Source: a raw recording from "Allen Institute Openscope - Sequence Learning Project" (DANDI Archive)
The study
Head-fixed mice on a running wheel passively watch three 2 s natural movie clips (A, B, C) while two-photon imaging records four visual cortical areas at two depths each. Sessions in random order come before and after training sessions with the fixed sequence A-B-C. The study asks whether cortical neurons come to predict a learned sequence.

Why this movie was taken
It is one excerpt of many, not chosen for what it shows. Training session, repeats 156-166 of 500, no earlier training on record, 16 min in. Awake male mouse 684475, 102 days old (Cux2-CreERT2;Camk2a-tTA;Ai93(TITL-GCaMP6f)); anteromedial visual cortex (AM), 175 um deep. GCaMP6f in upper-layer excitatory neurons brightens when a cell fires. Left: fluorescence, fixed contrast. Right: same field as dF/F against each pixel's median in this clip, 0% (black) to +21% (white), more smoothed; flickering speckle is noise. 142 frames, 0 to 59.26 s, 4 raw frames averaged each (about 0.4 s); single plane, motion-corrected, shrunk; pixels 1.21 µm. Clips run back to back: A starts at 2.8 s and about every 6 s after, B 2 s and C 4 s after each A; C also starts at 0.8 s. Mean running speed 0 cm/s throughout.

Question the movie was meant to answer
Does fluorescence in this field change during the repeated sequence, where and when, and is any change tied to a particular clip?

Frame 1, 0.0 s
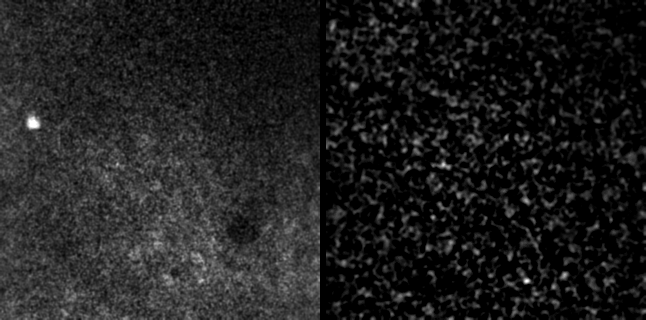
This is upper-layer cortex in the anteromedial visual area of an awake, motionless mouse. Excitatory neurons here receive input from lower visual areas, feedback and neighbouring cells, and local inhibition keeps their firing sparse. When a neuron spikes, calcium enters through voltage-gated channels and binds GCaMP6f, which brightens quickly and fades over several hundred milliseconds, so each 0.4 s frame blends spikes together. The repeated A-B-C order tests whether neurons respond to one clip's content or, with experience, to its predictable place in the sequence. Ten-odd repeats can reveal clip-locked activity, but cannot by themselves establish prediction.

Clip B is now in its second half, and the population looks mostly quiet. Diffuse neuropil, the mesh of dendrites and axons, dominates the resting fluorescence, with a few faint cell bodies in the lower half. A round dark gap is probably a blood vessel, and the dim upper corner may lie under a surface vessel or express less indicator. One compact body at the left edge is intensely bright yet absent from dF/F, so it sits near its own median: probably an indicator-overloaded cell or autofluorescent material. Two tiny foci, one among the lower somata, rise above baseline in dF/F and match bright raw spots; they may be active processes, but one frame cannot exclude noise.

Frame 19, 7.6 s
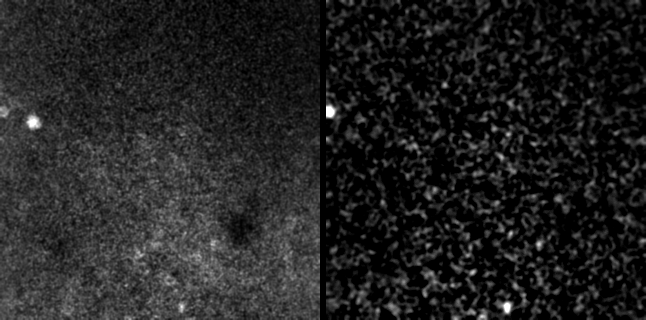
The cortex fires sparsely, with different cells or processes active at different moments rather than a shared response. The focus left of centre that was faint at first is already strong late in B, stays bright about 0.5 s into C amid weak, patchy neuropil brightening, and is back at baseline by late C. Its persistence supports real activity, and its start before C argues against a pure C-onset response. About 0.1 s into A, a compact source near the centre and a spot to its right brighten for a single frame, too briefly to interpret alone. Just after B begins, two separate sites flare, one near the left edge and one below the vessel, and both are quiet by late B. GCaMP6f's lag and frame averaging mean they could reflect spikes late in A.

Now, 0.8 s into the next C, a cell at the left edge lights up, its ring-like raw signal fitting a soma with indicator excluded from the nucleus, along with a small spot at the lower border. The left-of-centre focus is not evident, so nothing yet repeats with C. The overloaded-looking body stays steadily bright, as expected if it does not report spiking.

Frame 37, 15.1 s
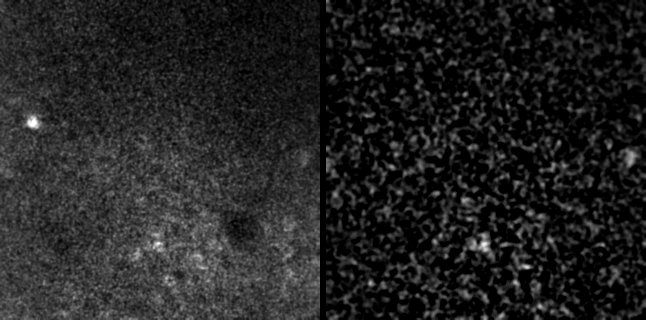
The cortex keeps firing sparsely, and most active sites change between comparable points in the sequence. The left-edge cell and lower-border spot fall silent by late C. A small focus just above the centre lights up about 0.4 s before A begins, so its spikes came late in C. At the C-to-A boundary it is joined by a stronger compact source below and to its right, at the site of the right-hand spot that flared for one frame at the previous A onset. Both are dark by 0.9 s into A, when two other cells flare briefly, and the field then stays quiet through B.

About 1.1 s into the next C, neither the left-edge cell nor the lower-border spot returns; instead a small process-like source lights near the right edge. It brightens to a peak as C ends, and a broader, fainter patch remains there just after A begins. Some lower somata also brighten modestly, though their rings are sharper in that frame, so a slight focus shift could contribute. The central sources are silent at this boundary, so clip locking remains unsupported.

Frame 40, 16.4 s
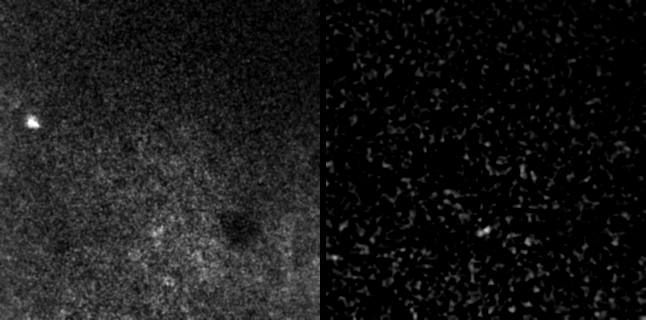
A small source among the lower somata becomes active during the second half of A, while the rest of the population falls quiet. The right-edge patch and the modest brightening of the lower somata are both gone within one frame. GCaMP6f could decay that fast after a brief spike or two, but the soma rings soften at the same time, so a slight focus shift may have caused part of the earlier rise. The diffuse dF/F background drops as well, but by a similar amount in the dim corner and the vessel, so scattered or stray light is likelier than a fall in neuropil firing.

About 1.2 s into A, a compact focus appears just above the soma that had brightened, and it is weaker but still present 0.4 s later. The vessel and the bright body stay almost in place, so this is probably a neighbouring cell or dendrite rather than the same soma displaced. Its rise and partial fade fit a short spike burst. The same site gave at most a trace late in the previous A, so this does not yet link it to that clip.

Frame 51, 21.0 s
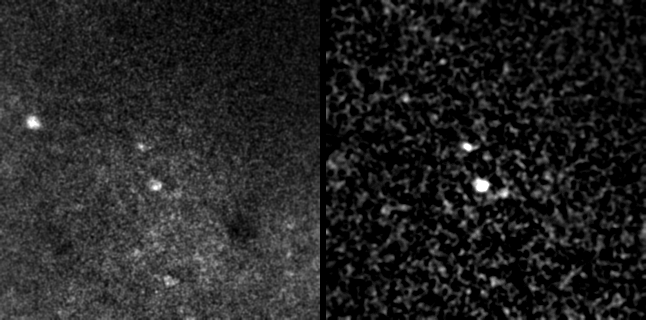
The sparse firing now shows its first hint of repetition around the C-to-A boundary. After a mostly quiet B and early C, the small source among the lower somata that was weakly active in mid-A fires strongly about 1.4 s into C, then is back at baseline 0.4 s later. Activity at nearly the same spot during two different clips argues against a strict preference for either.

About 0.2 s before A begins, the focus above the centre flares together with a weaker spot below and to its right, at the sites that flared near 8.8 s. About 0.2 s into A both are still bright, and a compact body lying between them has gone from dark to the brightest of the three. The focus and spot were therefore driven by late C, whereas the body's spikes may have come only as A appeared. They may be neurons with different inputs, or parts of one cell. Some of these sites were active at three boundaries out of four, but not near 14.8 s, which suggests an unreliable response; chance remains possible, and prediction cannot be inferred.

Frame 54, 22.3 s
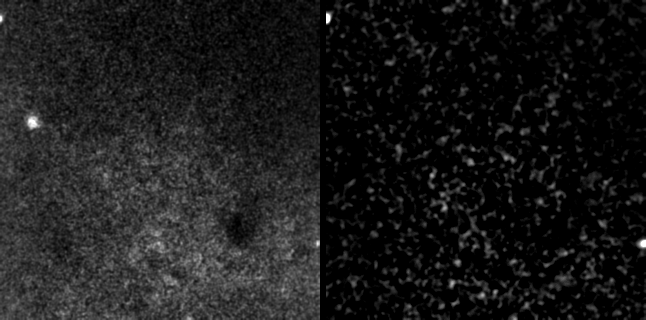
The central pair falls silent and activity moves to different cells or processes at the field's edges, so firing stays sparse as A proceeds. The smaller focus and the weak spot beside the central body are already at baseline 0.6 s into A, while the body itself is still bright, then dark by 1.1 s. The body probably fired more or later spikes. Alternatively, if these are parts of one neuron, a thin process could clear its calcium faster than a larger compartment, so the staggered decay does not settle whether they are separate cells.

About 1.1 s into A, a source at the upper left edge lights up and stays bright 0.4 s later, when another flares at the right edge. The vessel and the bright body barely move, favouring spiking over drift into view, but the border cuts both sources, so soma and process cannot be told apart. The lower-soma source active in mid-A last cycle does not clearly return, weakening the case that it is tied to A.

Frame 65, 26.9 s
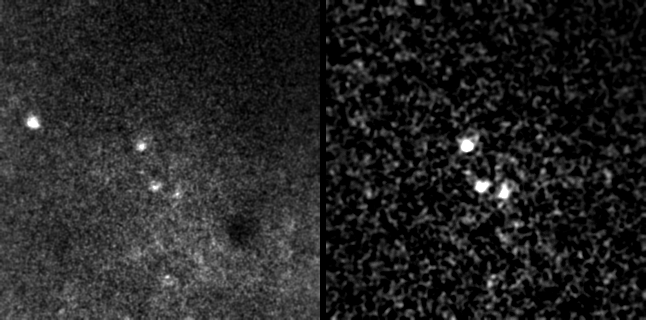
The central group fires together again at the C-to-A boundary, its fourth appearance in five, strengthening the hint of sequence-locked activity. All sites are dark at 26.1 s. The focus and, more faintly, the spot light first, in the last few tenths of a second of C, while the compact body is still dark. About 0.1 s into A all three are strong. The first two sites must therefore have been driven by C's final images, or by anticipation of A, which would look identical. The body's later rise leaves room for early-A drive. The steady vessel and bright body argue against focus drift.

Earlier, the upper-left edge source active in A faded. An elongated left-edge source began at the very end of A, was brightest about 0.7 s into B and had largely decayed 0.4 s later. At that same peak a second upper-left cell, just inside the edge, fired, and so did the compact central body, alone among its group. The body is thus not silent outside the boundary. The group stayed dark for the rest of B and most of C.

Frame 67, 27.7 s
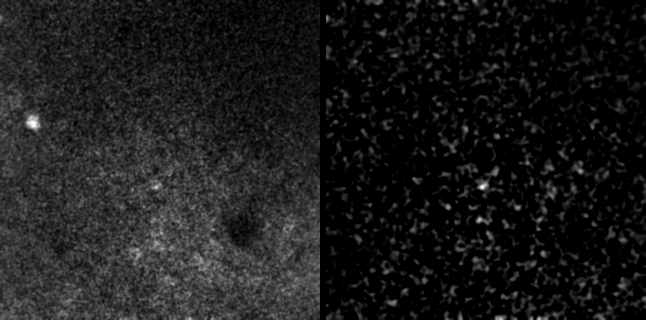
The central group switches off in sequence, so its members did not simply fire one shared burst. About 0.5 s into A, the focus up and to the left and the spot beside the compact body have fallen to weak remnants, at a speed compatible with GCaMP6f decay after their spikes stopped. The body stays about as bright, then drops to half that signal or less by 0.9 s.

The body also outlasted the others in the previous cycle, but here all three were strong at the start, so a larger initial response is a less convincing explanation. In both cycles the body also lit up after the other two. It probably kept spiking into early A, which favours separate neurons with different drive, though slower calcium clearance in a larger compartment of one cell remains possible. Diffuse signal also falls, but as much in the dim corner as in bright tissue, so this need not be reduced network activity. Early-A firing could include a visual response to A, without showing prediction.

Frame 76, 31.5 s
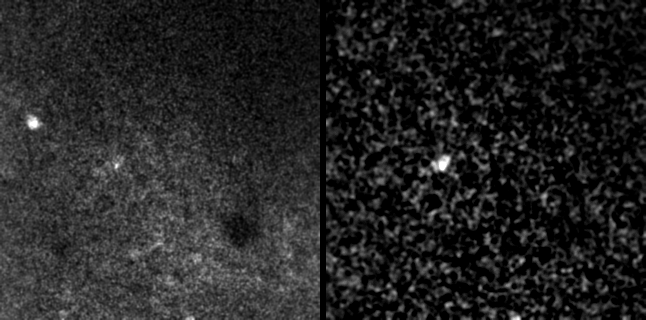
Sustained local activity now spans the B-to-C change, after a quiet early B. About 1.5 s into B, a pinpoint source up and to the left of the now-silent compact body lights up. It is larger and bright 0.3 s into C, and still strong 0.4 s later. One brief spike would have faded by then, so spiking probably continued. The spread from a point to a cluster may mean that a thin process filled with calcium before a larger compartment, or that neighbouring processes joined.

The same site followed a similar late-B to early-C course in the first cycle. Starting in B argues against a pure C response, and the four silent cycles in between argue against reliable locking. A lower-border spot also flares late in B and again 0.7 s into C.

Before this, about 1.4 s into A, the upper-left edge source fires strongly at the place and phase where it fired in the previous cycle, a possible mid-A response.

Diffuse signal rose during B by a similar amount in tissue and in the dim upper region, so it is probably scattered or stray light more than neuropil activity.

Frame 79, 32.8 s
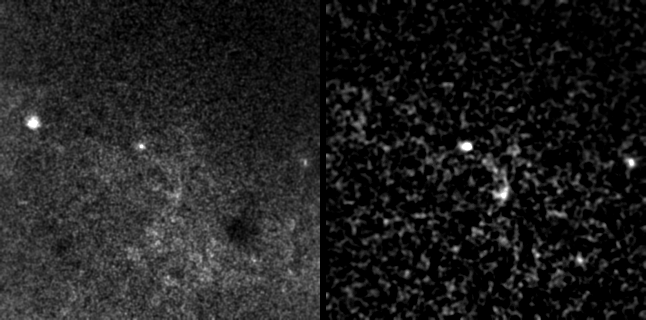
Neurons near the centre fire again at the C-to-A boundary, for the fifth time in six, so the sequence-locked pattern is firmer. The upper focus is intense, and an elongated, process-like patch peaks below and to its right at the site of the usual spot, while the compact body between them is still dark. The focus and spot again come first, as expected if they are separate from the body and share input with each other. Both were near baseline 0.4 s earlier, and the vessel stays put. The signal coincides with A onset, favouring late-C spikes, though frame averaging may include early A; end-of-C drive and anticipation remain indistinguishable.

The late-B cluster faded through C to a faint patch, and the lower-border spot went silent, so neither kept firing to the boundary. A right-edge source rises late in C, at the same place and phase as the one seen three cycles ago.

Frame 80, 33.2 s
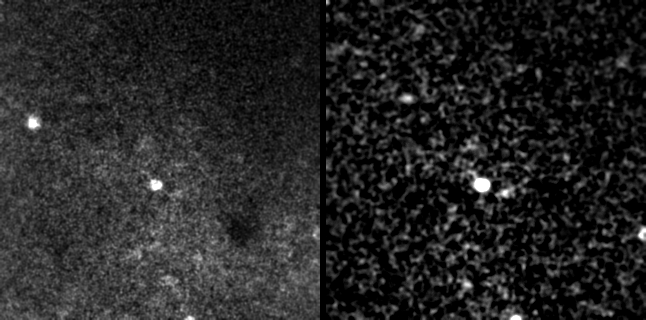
The central group switches on in sequence rather than as one burst. About 0.4 s into A, the compact body goes from dark to its brightest. The focus up and to its left falls to a weak remnant, and the elongated patch shrinks to a small spot at the body's right.

The vessel and the overloaded-looking body hold position, so drift is unlikely. One member rising as another fades favours separate neurons and fits the last two cycles, when the focus and spot also led and the body outlasted them. The late-C members cannot be responding to A, but the body's late rise leaves room for early-A spikes, so a visual response to A is a good candidate for the body alone.

The late-C right-edge source goes silent, while another lower on that edge flares. A lower-border spot flares too, near where one fired early in the first A, so it may have a weak link to A.

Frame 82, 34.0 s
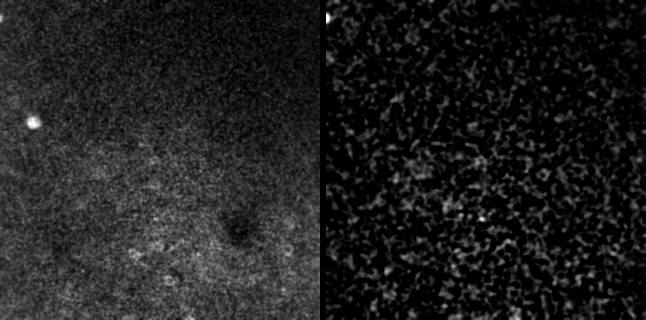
The compact body's burst ends early in A, closing the central group's activity for this cycle. Its signal collapses from its brightest to a weak remnant by 0.8 s into A and is gone by 1.2 s, so spiking probably stopped soon after the peak and GCaMP6f simply decayed. The body also went dark by about 1.1 to 1.4 s into A in the last two cycles, so its active window looks fairly consistent: just after A onset, not throughout A. The spot to its right disappears too.

The right-edge source is silent within one frame, whereas the lower-border spot holds longer before fading, suggesting it fired longer. At 1.2 s into A, the upper-left edge source lights up for the third A in a row, each time 1.1 to 1.4 s after A begins. That makes it a good candidate for a mid-A response, though the border cuts it.

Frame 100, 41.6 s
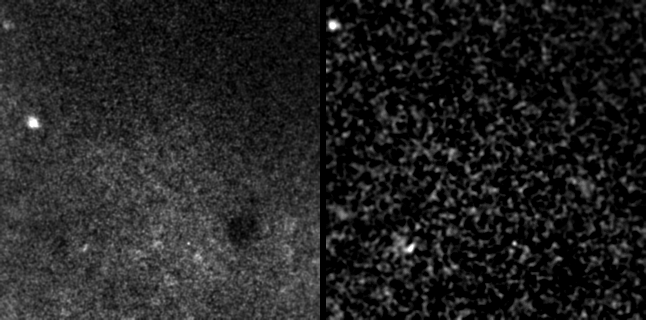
A source just left of centre stays active, or fires repeatedly, from B into C, while other cells fire briefly around it. The same spot is bright about 0.5 s into B, late in B and 1 to 1.4 s into C, then weak just after A begins. Last cycle the same site followed a late-B to early-C course; drive spanning both clips fits better than a response to C's onset. A lower soma-like source flares only late in B. The compact central body also gives a weak flare 0.5 s into B, close to the phase of its earlier flare in B.

At the C-to-A boundary the central group responds only weakly: the upper focus lights just before A and persists 0.3 s into it, but the body stays close to baseline. This is a partial response rather than a clear failure. At 1.5 s into A a ring-like soma near the right edge fires, silent by 0.8 s into B. An upper-left cell is then bright; it lies just inside the edge source linked to A and fired at the same phase of B three cycles ago, so it is a separate neuron.

Two small lower sources light together in early A and again in B, dim between: shared firing or a small focus shift.

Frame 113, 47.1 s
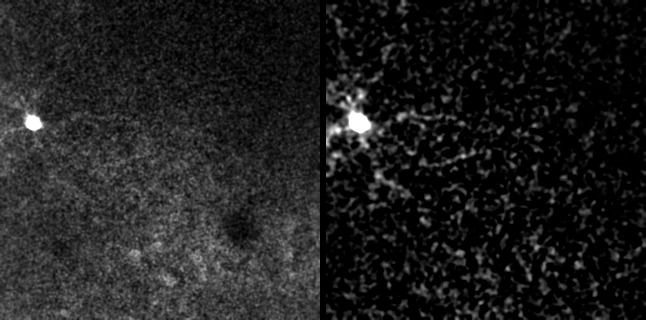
The bright body near the left edge, close to its own median until now, fires massively around the A-to-B change. It was unremarkable 1.4 s into A. By 0.3 s into B it saturates dF/F, short processes radiate from it, and thin beaded strands run toward the centre. Calcium filling its probable dendrites marks it as a living neuron, so autofluorescence or an unresponsive indicator-overloaded cell was the wrong reading. A strong burst with back-propagating spikes, perhaps dendritic calcium spikes, would explain this. The vessel stays put, excluding drift as the main cause, and the rest of the field does not brighten with it, so this is one cell's event. The body stayed steady near earlier B onsets, so locking to B is unsupported.

Earlier, the lower-left source and a neighbouring patch fired late in B and faded in C. The central group was quiet 0.2 s before and 0.6 s into A, its second clear failure after the one near 14.8 s, leaving six boundaries of eight with at least partial activity. The upper-left edge source flared weakly 1.4 s into A, its fourth event at about this phase.

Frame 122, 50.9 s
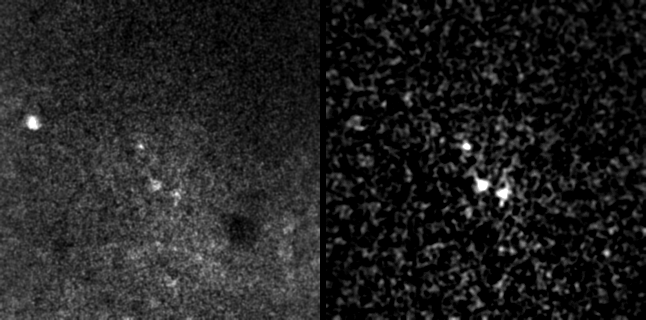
The central group fires again at the C-to-A boundary, making seven of nine and showing that the weak and absent responses at the last two were not a permanent loss of responsiveness. The upper focus, compact body and spot to its right are all strong in the frame that begins at A onset, at the same sites. A faint signal near the upper focus at 1.6 s into C suggests that member began firing before A, although it is little above noise. The other two were still dark then. For the focus this fits the earlier boundaries and favours late-C drive or anticipation over a visual response to A, but cannot separate those two; the body may still be responding to A itself.

The bright left-edge neuron's burst has ended. Its dendrites had faded by about 1 s into B and its soma more slowly, with a weak somatic remnant lasting into C. Thin dendrites probably clear calcium faster than the soma, and abundant indicator could prolong the somatic tail. A lower right-edge source fired briefly late in B, followed by the right-edge source that had fired late in C in earlier cycles, so that site is not tied to one clip.

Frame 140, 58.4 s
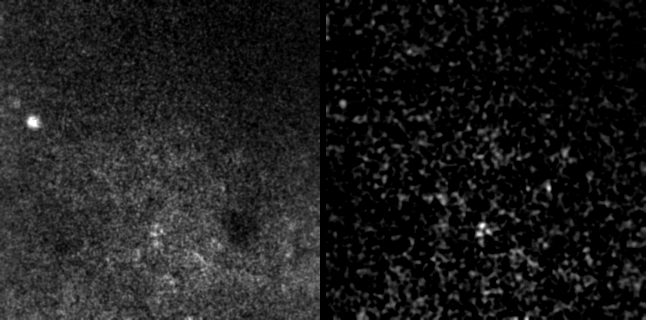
The central group fires in order at the last C-to-A boundary too, making eight of ten, but its soma is not exclusive to that moment. After the 50.9 s boundary the soma brightens further as its partners fade, holds until 0.8 s into A, then goes dark. The same site reactivates more weakly 0.5 s into B, as it did early in two earlier B clips, and is dark again through C. Just before the next A the upper focus and, more faintly, the right-hand spot light up; 0.4 s later they have faded and the soma saturates dF/F, its ring-like raw signal fitting a cell body. This repeated order favours separate neurons: focus and spot driven late in C, the soma in the opening of A.

A left-edge cell fires strongly 0.5 s into B, at the site that fired in B near 23.5 s, followed by the upper-left cell that fires 0.7 to 0.9 s into B. The source left of centre recurs from late B to 0.6 s into C, then fades. Right-edge processes light as C ends and persist into A; by 1.6 s a lower-soma cluster and a faint upper-left cell brighten. A steady vessel argues against large drift. Clip-phase preference is supported, but these fixed-order repeats cannot separate image-driven responses from prediction.

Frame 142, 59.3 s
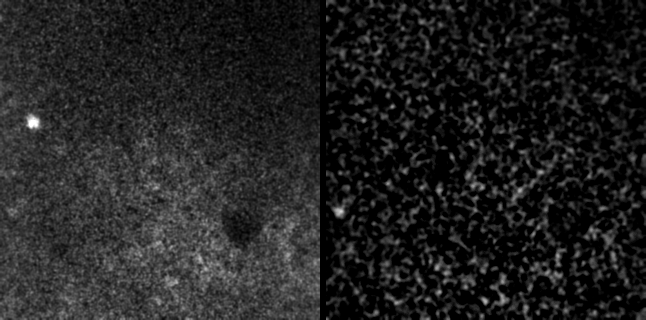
The population hands activity to other cells once more as A gives way to B. The lower-soma cluster and the faint upper-left cell fall silent by about the clip change, a speed that fits brief spiking followed by GCaMP6f decay. A lower right-edge source and a small spot among the lower somata then light weakly and are gone one frame later.

About 0.4 s into B, a soma-sized source at the left edge, well below the bright neuron, becomes active and has a faint raw counterpart. It is the site that fired strongly early in B near 23.5 and 53.4 s and more weakly near 35.3 s, so drive by B's opening images is likely, though it skips cycles. Diffuse dF/F rises even in the dim upper region while the vessel gap does not sharpen, so scattered or stray light is likelier than a focus change.

The central group stays quiet, consistent with its preference for the C-to-A boundary. That preference remains the clearest sequence-linked change here, though unreliable, and does not demonstrate learned prediction.

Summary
Upper-layer excitatory neurons in AM fire sparsely: selective input and local inhibition keep most quiet, while spikes in a few admit calcium and brighten GCaMP6f for several hundred milliseconds. Quiet means no detected burst, because single spikes are often missed in this driver line (PMC8060029). Throughout these 59 s in a motionless mouse, single cells or processes flared and faded, several of them at preferred phases of the clips.

The main example is a central group: a compact soma, a focus about 50 µm away and a spot about 30 µm to the soma's other side. Some or all of it was active at eight of ten C-to-A boundaries (near 2.9, 8.8, 21, 27, 33, 39, 51 and 57 s, weakly at 2.9 and 39), but not near 15 or 45 s. The focus and spot usually lit first, often just before A; the soma then peaked 0.1-0.6 s into A.

Three cells at the left border also recurred: one 1.1-1.4 s into A (22, 28, 34 and weakly 46 s), one early in B (23.5, 53.4, weaker at 35.3 and 59.3 s) and one 0.7-1.1 s into B (23.5, 42, 54 s). A source left of centre fired around late B to C in four cycles. At 47.1 s the very bright left neuron burst strongly, filling probable dendrites, and recovered over several seconds.

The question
Yes, in a few small sites. The central group follows the C-to-A change, and the three left-border cells follow A or B; for each of these, none of 2,000 random time shifts within cycles gave as strong a phase preference. Each still skipped cycles, and the soma also fired weakly early in B three times. Diffuse fluorescence rises and falls with the clips too, but by a similar absolute amount in tissue, the dim corner and the vessel, so it is probably stray screen light or scattered signal rather than local firing.

This movie alone cannot separate late-C drive, A-onset response and learned anticipation. A recording of the same field one day earlier, with clips and grey in random order and no recorded A-B-C training, largely can, if the sites match as their positions indicate. There the spot fired around all six C endings, including both followed by C rather than A, and at none of 24 other boundaries. The soma fired at eight of ten A onsets, including those after grey or another A, and at none of 20 other onsets. Image content, late C for the spot and early A for the soma, therefore suffices; learned prediction is not needed.

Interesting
1. The central group is probably separate neurons with adjoining preferences, late C and early A, that look like one boundary response when C always precedes A (26.9 s, 32.8-33.2 s, 57.2 s). Fairly confident; faster imaging and matched cells across all repeats would test it, and omitting A would expose any added anticipation.

2. The left neuron was persistently bright but otherwise steady, then burst at 47.1 s with signal in radiating, beaded processes. It was equally bright one day before and five days after, without such a burst in those clips. It may carry excess indicator or altered calcium handling. I am confident that it responded, unsure why. Epileptiform events, seen in one of seven mice of this genotype, typically cover large cortical regions (PMC5604087); here the rest of the field did not rise, which argues against one. Targeted recording during imaging would tell.

3. The central group failed at two boundaries and was weak at two more while the clips stayed the same. Internal state, such as arousal or gaze, may gate the response. Low confidence, since ten boundaries are few; pupil and eye tracking across all 500 repeats would test it.

